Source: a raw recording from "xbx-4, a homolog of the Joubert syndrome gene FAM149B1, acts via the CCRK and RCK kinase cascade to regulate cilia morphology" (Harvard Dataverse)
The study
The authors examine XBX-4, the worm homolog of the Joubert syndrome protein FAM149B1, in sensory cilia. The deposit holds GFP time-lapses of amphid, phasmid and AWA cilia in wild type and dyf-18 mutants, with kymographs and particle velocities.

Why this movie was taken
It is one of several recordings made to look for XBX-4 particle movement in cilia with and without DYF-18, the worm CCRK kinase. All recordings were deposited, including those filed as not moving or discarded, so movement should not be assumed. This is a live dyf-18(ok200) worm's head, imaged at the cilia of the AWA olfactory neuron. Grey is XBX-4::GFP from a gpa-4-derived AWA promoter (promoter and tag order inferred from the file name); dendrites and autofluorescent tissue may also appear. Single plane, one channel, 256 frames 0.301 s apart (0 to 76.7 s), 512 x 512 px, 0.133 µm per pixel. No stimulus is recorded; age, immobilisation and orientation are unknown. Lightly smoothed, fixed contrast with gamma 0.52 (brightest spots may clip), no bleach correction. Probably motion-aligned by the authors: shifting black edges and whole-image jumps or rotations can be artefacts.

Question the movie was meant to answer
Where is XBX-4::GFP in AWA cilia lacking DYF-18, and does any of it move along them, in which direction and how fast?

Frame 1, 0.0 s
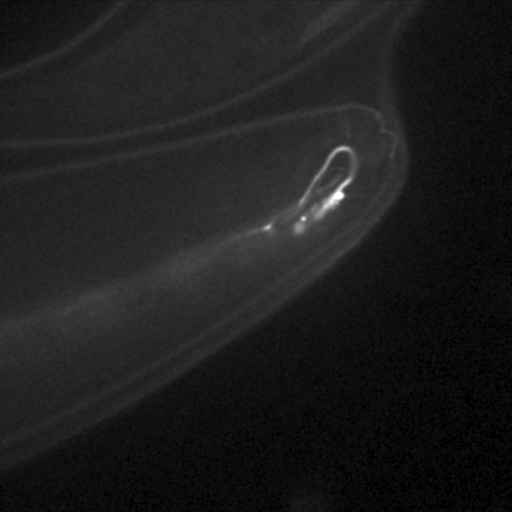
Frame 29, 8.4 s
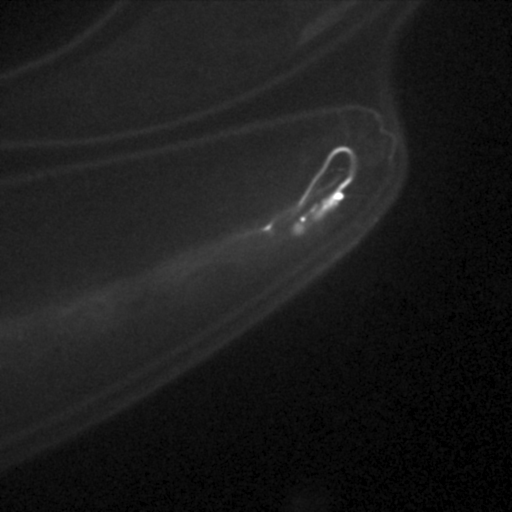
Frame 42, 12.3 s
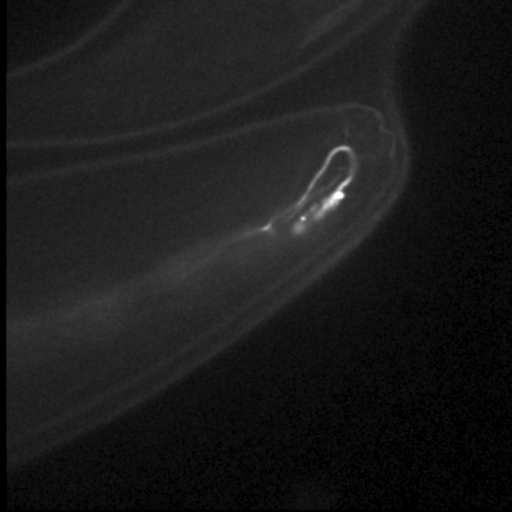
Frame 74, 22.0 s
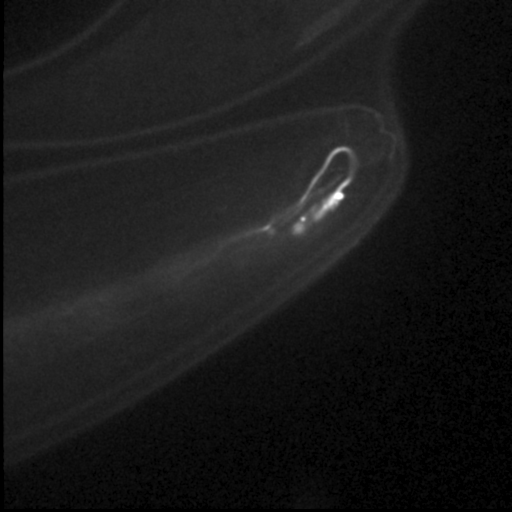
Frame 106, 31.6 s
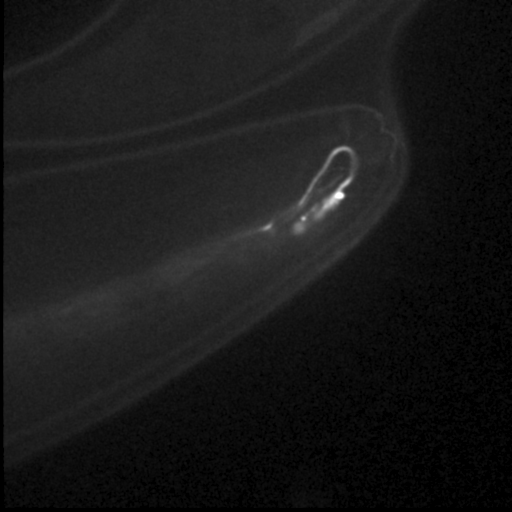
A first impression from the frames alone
XBX-4 particles roughly treble their speed around the hairpin and reach about 1.7 µm/s in a dyf-18 mutant. From the earlier notes, particles move at about 0.6 µm/s on the first arm and a median of about 1.75 µm/s on the return arm, always away from the deposit. A slow start followed by acceleration resembles the kinesin-II to OSM-3 handover known from other worm cilia. The final speed, however, exceeds the usual 1.2-1.3 µm/s for anterograde trains and is close to dynein speed. Foreshortening is an unlikely cause of the slow segment: a threefold reduction needs a tilt near 70 degrees, which would take an arm several µm long far out of focus, yet much of it is sharp in one plane. Possible explanations are a motor handover, unusually fast OSM-3 without the CCRK/DYF-5 pathway, drag or crowding near the deposit, or dynein transport with the orientation reversed. The motors are not visible here.

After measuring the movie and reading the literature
Ciliary particles speed up along a folded cilium
In two of three worms lacking the kinase DYF-18 whose particles could be tracked, particles of the ciliary protein XBX-4 leave a bright deposit slowly and move two to three times faster beyond the cilium's fold, but which end is the base, and so which motor carries them, is not settled.

Cilia are fed by trains that kinesin-II and then OSM-3 haul outward and dynein hauls back. In this dyf-18 worm an AWA cilium runs from a bright deposit to the nose, folds and runs back. The first reader claimed that XBX-4 particles treble their speed around the fold.

What is missing comes first: no base marker, labelled motor, temperature or measurable wild type, so neither the motor nor any effect of DYF-18 can be tested.

The regional speeds are right. After registration, one kymograph along the path gives about 0.55 µm/s beside the deposit, 0.85 at the apex and 1.75 on the return arm. Cross-correlation agrees from the apex on. All 10 of 10 bands traced across the apex accelerate, about twofold. The rise is gradual and ends 4-5 µm after the bend. The full threefold change compares regions: correlation between first arm and return arm fails or only reaches the null, and within 3 µm of the deposit reverse correlation slightly exceeds forward. There the outward direction rests on the bands, Radon peaks and spectral power.

Speed-up along one path appears in 2 of 3 tracked dyf-18 movies. Movie 023 goes from 0.6 to 1.2-1.3 µm/s. In 012 the first cilium stays at 0.7-0.84, and a separate process is fast, then slow behind its spot. A speed near 1.7 occurs in 1 of 3. Movie 043 was not tracked and two wild-type movies gave no coherent motion.

A single plane can understate speed on tilted stretches, but in-focus stretches are slow too. Smoothing, alignment or a scale error cannot make a gradient along one path.

If the deposit is the base, the profile resembles the published kinesin-II to OSM-3 takeover, and 023 has ordinary values, but the main movie ends unusually fast. If it is a swollen tip, 1.7 µm/s is ordinary dynein, but the slow start is not. I favour the base, about 50% against 35%. Bands persist about 3 µm behind the posterior spot, a hazy process enters the 023 bulb, and no equal return flow exists on the return arm. Against it, two filaments meet at the spot, and speed dips there.

The source paper could not be read; the record lists kymographs and velocities. The acceleration is a new case of a known kind. Super-fast outward transport is possible but rests on one animal and an unproved orientation.

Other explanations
(1) Deposit is a swollen tip, spot is the base, dynein carries trains home: about 35%. FOR: 1.7 µm/s equals published IFT-dynein speed; dip at the spot here and slowing at the spot in 012, as in a transition zone; filaments meet at the spot; tip accumulation is plausible when this kinase pathway fails. AGAINST: published retrograde speed is constant along both segments, not 0.55 near the tip; 023 reaches only 1.2-1.3; bands persist just behind the spot; no equal opposing flow on the return arm to feed a tip. (2) Different populations or overlapping cilia on the two arms: about 10%. FOR: first-arm to return-arm correlation fails or only reaches the null. AGAINST: 10 of 10 traced bands accelerate smoothly across the apex; similar peak rates. (3) Projection or focus as the sole cause: about 5%. A single plane underestimates speed on tilted stretches, and 4-7 µm is defocused; but in-focus stretches beside the deposit and at the apex are slow, and 023 repeats it in a sharp arm. (4) Averaging, smoothing, alignment, frame-rate or scale error: unlikely; the same factor applies to the whole path, and the main movie is not frame-averaged (012 is). Crowding near the deposit could add to (1) or the favoured model and is untested.

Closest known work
Nearest: PMC7018031 (opened), kinesin-II about 0.5 µm/s in vivo, gradual takeover by faster OSM-3. Same: slow start, gradual rise. Differs: general chemosensory cilia, no XBX-4, no dyf-18. PMC5331336 (opened): IFT dynein about 1.7 µm/s along both segments, slower in the transition zone. Same: final speed. Differs: no long slow start. PMC11593760 (opened): IFT in AWA measured only in the proximal stalk, with OSM-6. PMC11217292 (opened): dyf-5 mutations restore cilia in hyperactive OSM-3 worms; cites the 2007 dyf-5 speed paper. PMC13126320 (opened): xbx-4 behaviour only. Not openable: PMC1855366, PMC6482063, PMC8692433. Left as possibly new: a position-resolved XBX-4 speed profile in looped dyf-18 AWA cilia.

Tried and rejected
Speed step at the bend: rejected, gradual. Equal return flow on the return arm: rejected by injection; weak flow and the first arm not excluded. Drift and duplicated frames: unimportant. First-pass path in 023 missed the filament, redrawn. Reverse Radon peaks at the search limit (-2.55 or -3) look like common-mode flicker (inference). Seed-lag maps were noisy on the first arm. Beyond the tangle, 023 gave no reliable speed. Wild type gave no measurable motion.

